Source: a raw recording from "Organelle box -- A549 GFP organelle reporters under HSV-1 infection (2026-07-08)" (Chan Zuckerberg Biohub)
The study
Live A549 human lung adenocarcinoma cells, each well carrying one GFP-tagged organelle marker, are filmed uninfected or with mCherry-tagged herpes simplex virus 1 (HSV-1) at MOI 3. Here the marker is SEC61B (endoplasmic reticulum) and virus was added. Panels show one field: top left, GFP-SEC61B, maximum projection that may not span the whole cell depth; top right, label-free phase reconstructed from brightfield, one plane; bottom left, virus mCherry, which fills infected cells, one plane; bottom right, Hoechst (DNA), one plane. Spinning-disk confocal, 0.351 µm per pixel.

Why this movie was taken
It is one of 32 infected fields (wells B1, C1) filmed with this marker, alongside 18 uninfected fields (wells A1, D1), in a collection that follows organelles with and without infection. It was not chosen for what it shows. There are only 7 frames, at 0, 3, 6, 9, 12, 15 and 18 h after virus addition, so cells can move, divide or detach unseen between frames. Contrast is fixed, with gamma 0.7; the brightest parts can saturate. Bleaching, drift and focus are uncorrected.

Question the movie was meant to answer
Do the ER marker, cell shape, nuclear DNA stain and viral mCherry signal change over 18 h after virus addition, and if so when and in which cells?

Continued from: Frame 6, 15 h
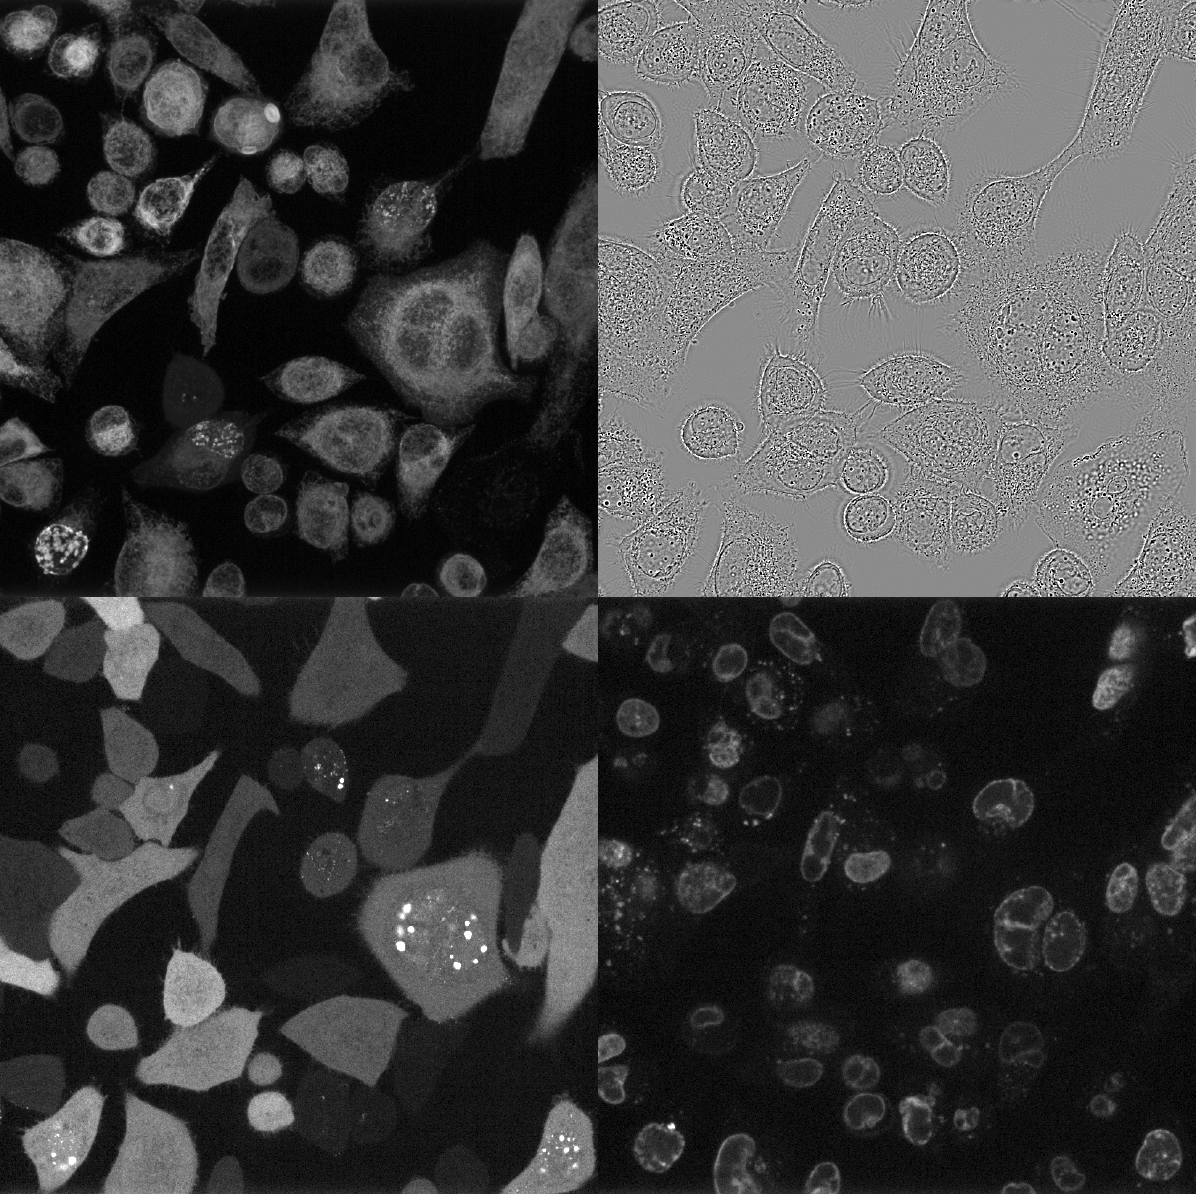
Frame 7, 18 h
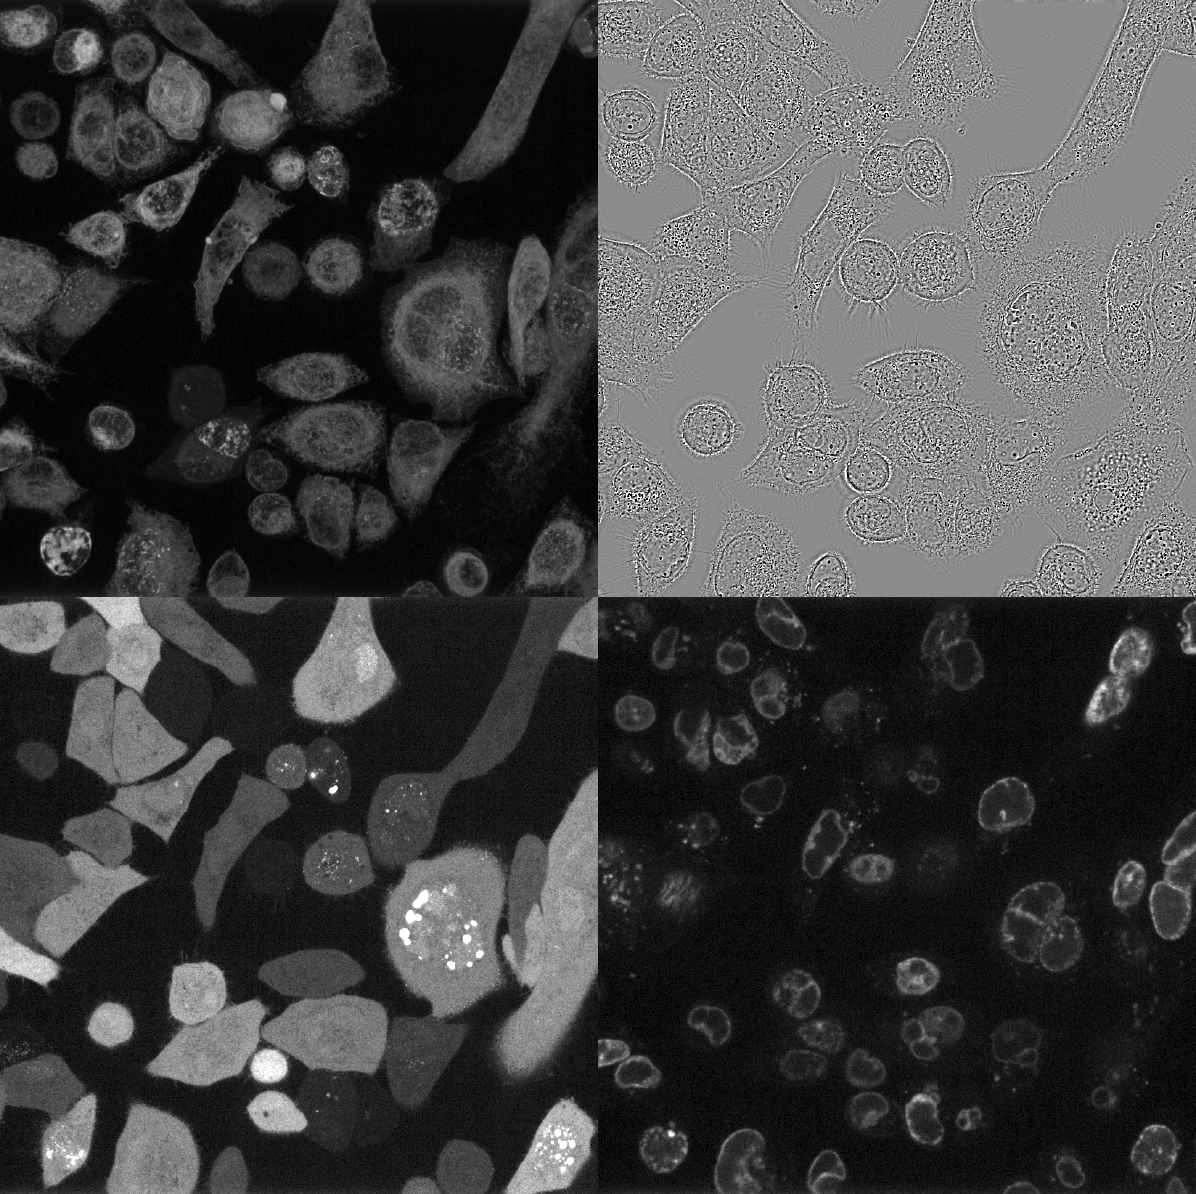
Nuclear ER remodelling is now spreading and, in some cells, coarsening as viral expression climbs. In the punctate edge cell the separate SEC61B bodies have become larger patches, probably by merging, and the cell above the multinucleate one shows a coarse SEC61B mesh over its nucleus; in the angular cell the bodies persist at much the same number and size. New bodies appear in a small punctate round cell and a broad cell at the field edge. All are mCherry-positive, so this change follows infection better than rounding or the earlier bars did. The multinucleate cell has the largest mCherry bodies, still growing, yet only fine SEC61B specks, so the two structures remain distinct.

Infection does not enforce rounding: two neighbouring cells re-spread side by side as their mCherry rises. The broad cell with two nuclei brightens more than threefold, with mCherry concentrated in one nucleus, suggesting that its nuclei differ in viral activity, unless a second cell overlaps. Across the bridge, the elongated two-nucleus cell has nearly caught up with its brighter partner, as expected if their cytoplasms mix, although its own viral expression could add to this. More nuclei show rim chromatin, while the round cell on retraction fibres remains nearly dark, so infection is still asynchronous at 18 h.

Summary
HSV-1 uses the nucleus for transcription and genome replication, and the ER for glycoprotein synthesis. Over 18 h the infected A549 cells changed in stages, each on its own schedule. From 0 to 3 h, cells stayed mostly spread, with perinuclear ER and lacy margins. By 6 h many had contracted or rounded, before clear mCherry. At 9 h mCherry filled a subset, several of these nuclei showed chromatin at the rim around a dim interior, consistent with replication compartments displacing host DNA, and several neighbours had probably fused. By 12 h most cells were positive, and nuclear mCherry puncta grew in some. At 15 h SEC61B gathered into bodies over the nuclei of three positive cells, and two more cells gained mCherry while apparently joined to others. By 18 h the SEC61B bodies had coarsened in two of the three and appeared in more cells, while other positive cells kept a recognisable network. Viral expression became detectable before this ER remodelling. Some cells re-spread as mCherry rose, so contraction was not a terminal stage.

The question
Yes, all four change. mCherry is at most a trace in one cell at 6 h, clear in some cells at 9 h, and in most by 12 h. Rim chromatin is clear from 9 h, mainly in positive cells, with one possible early case at 6 h. SEC61B bodies over nuclei appear at 15 and 18 h, in a subset of positive cells. Shape changes by 6 h but follows mCherry poorly within the field: dark cells round, and positive cells can stay or become spread. The SEC61B-covered area falls from 79% to 53% of this field, and also falls in two other infected fields; in three uninfected fields cells keep spreading and dividing, and coverage grows to 86–97%. Those controls also lack the widespread rim chromatin and the nuclear SEC61B bodies. These changes are thus associated with infection, although separate wells do not show the mechanism. Three-hour gaps make some identities uncertain, single planes can miss lifted nuclei, and bleaching makes overall dimming of SEC61B or Hoechst unreliable.

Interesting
First, SEC61B bodies over nuclei and nuclear mCherry puncta occur partly independently: the angular cell has the former, the multinucleate cell mainly the latter. They may be nuclear-membrane infoldings and viral product clusters, respectively. I am confident they differ, but unsure of their identities. Confocal stacks with lamin and viral-protein staining, then correlative electron microscopy, would test this.

Second, infected cells probably fuse. Between 6 and 9 h a SEC61B-poor and a SEC61B-rich cell became one evenly mCherry-filled cell with two nuclei, and a small cell vanished as a third nucleus appeared in the large binucleate cell; a later bridge carried mCherry into another cell. HSV glycoproteins can fuse cells, and some gB variants make the virus syncytial (PMC10892784). Another infected well shows a giant cell with many clustered nuclei, not seen in the uninfected fields. Confidence is moderate to high for fusion, lower for each single case, because overlap can mimic it: one two-nucleus outline later separated. Fusion could let virus reach new nuclei without an extracellular stage. Minute-scale imaging of mixed, differently labelled cells would test this.

Third, bright SEC61B bars formed in two rounded, mCherry-dark cells at 9 h and later vanished or shrank. Similar bright bodies occur in mitotic cells of uninfected wells, so they do not need virus; they may be reversible stacked ER linked to rounding, stress or marker overexpression. Endogenous SEC61B tagging would help.

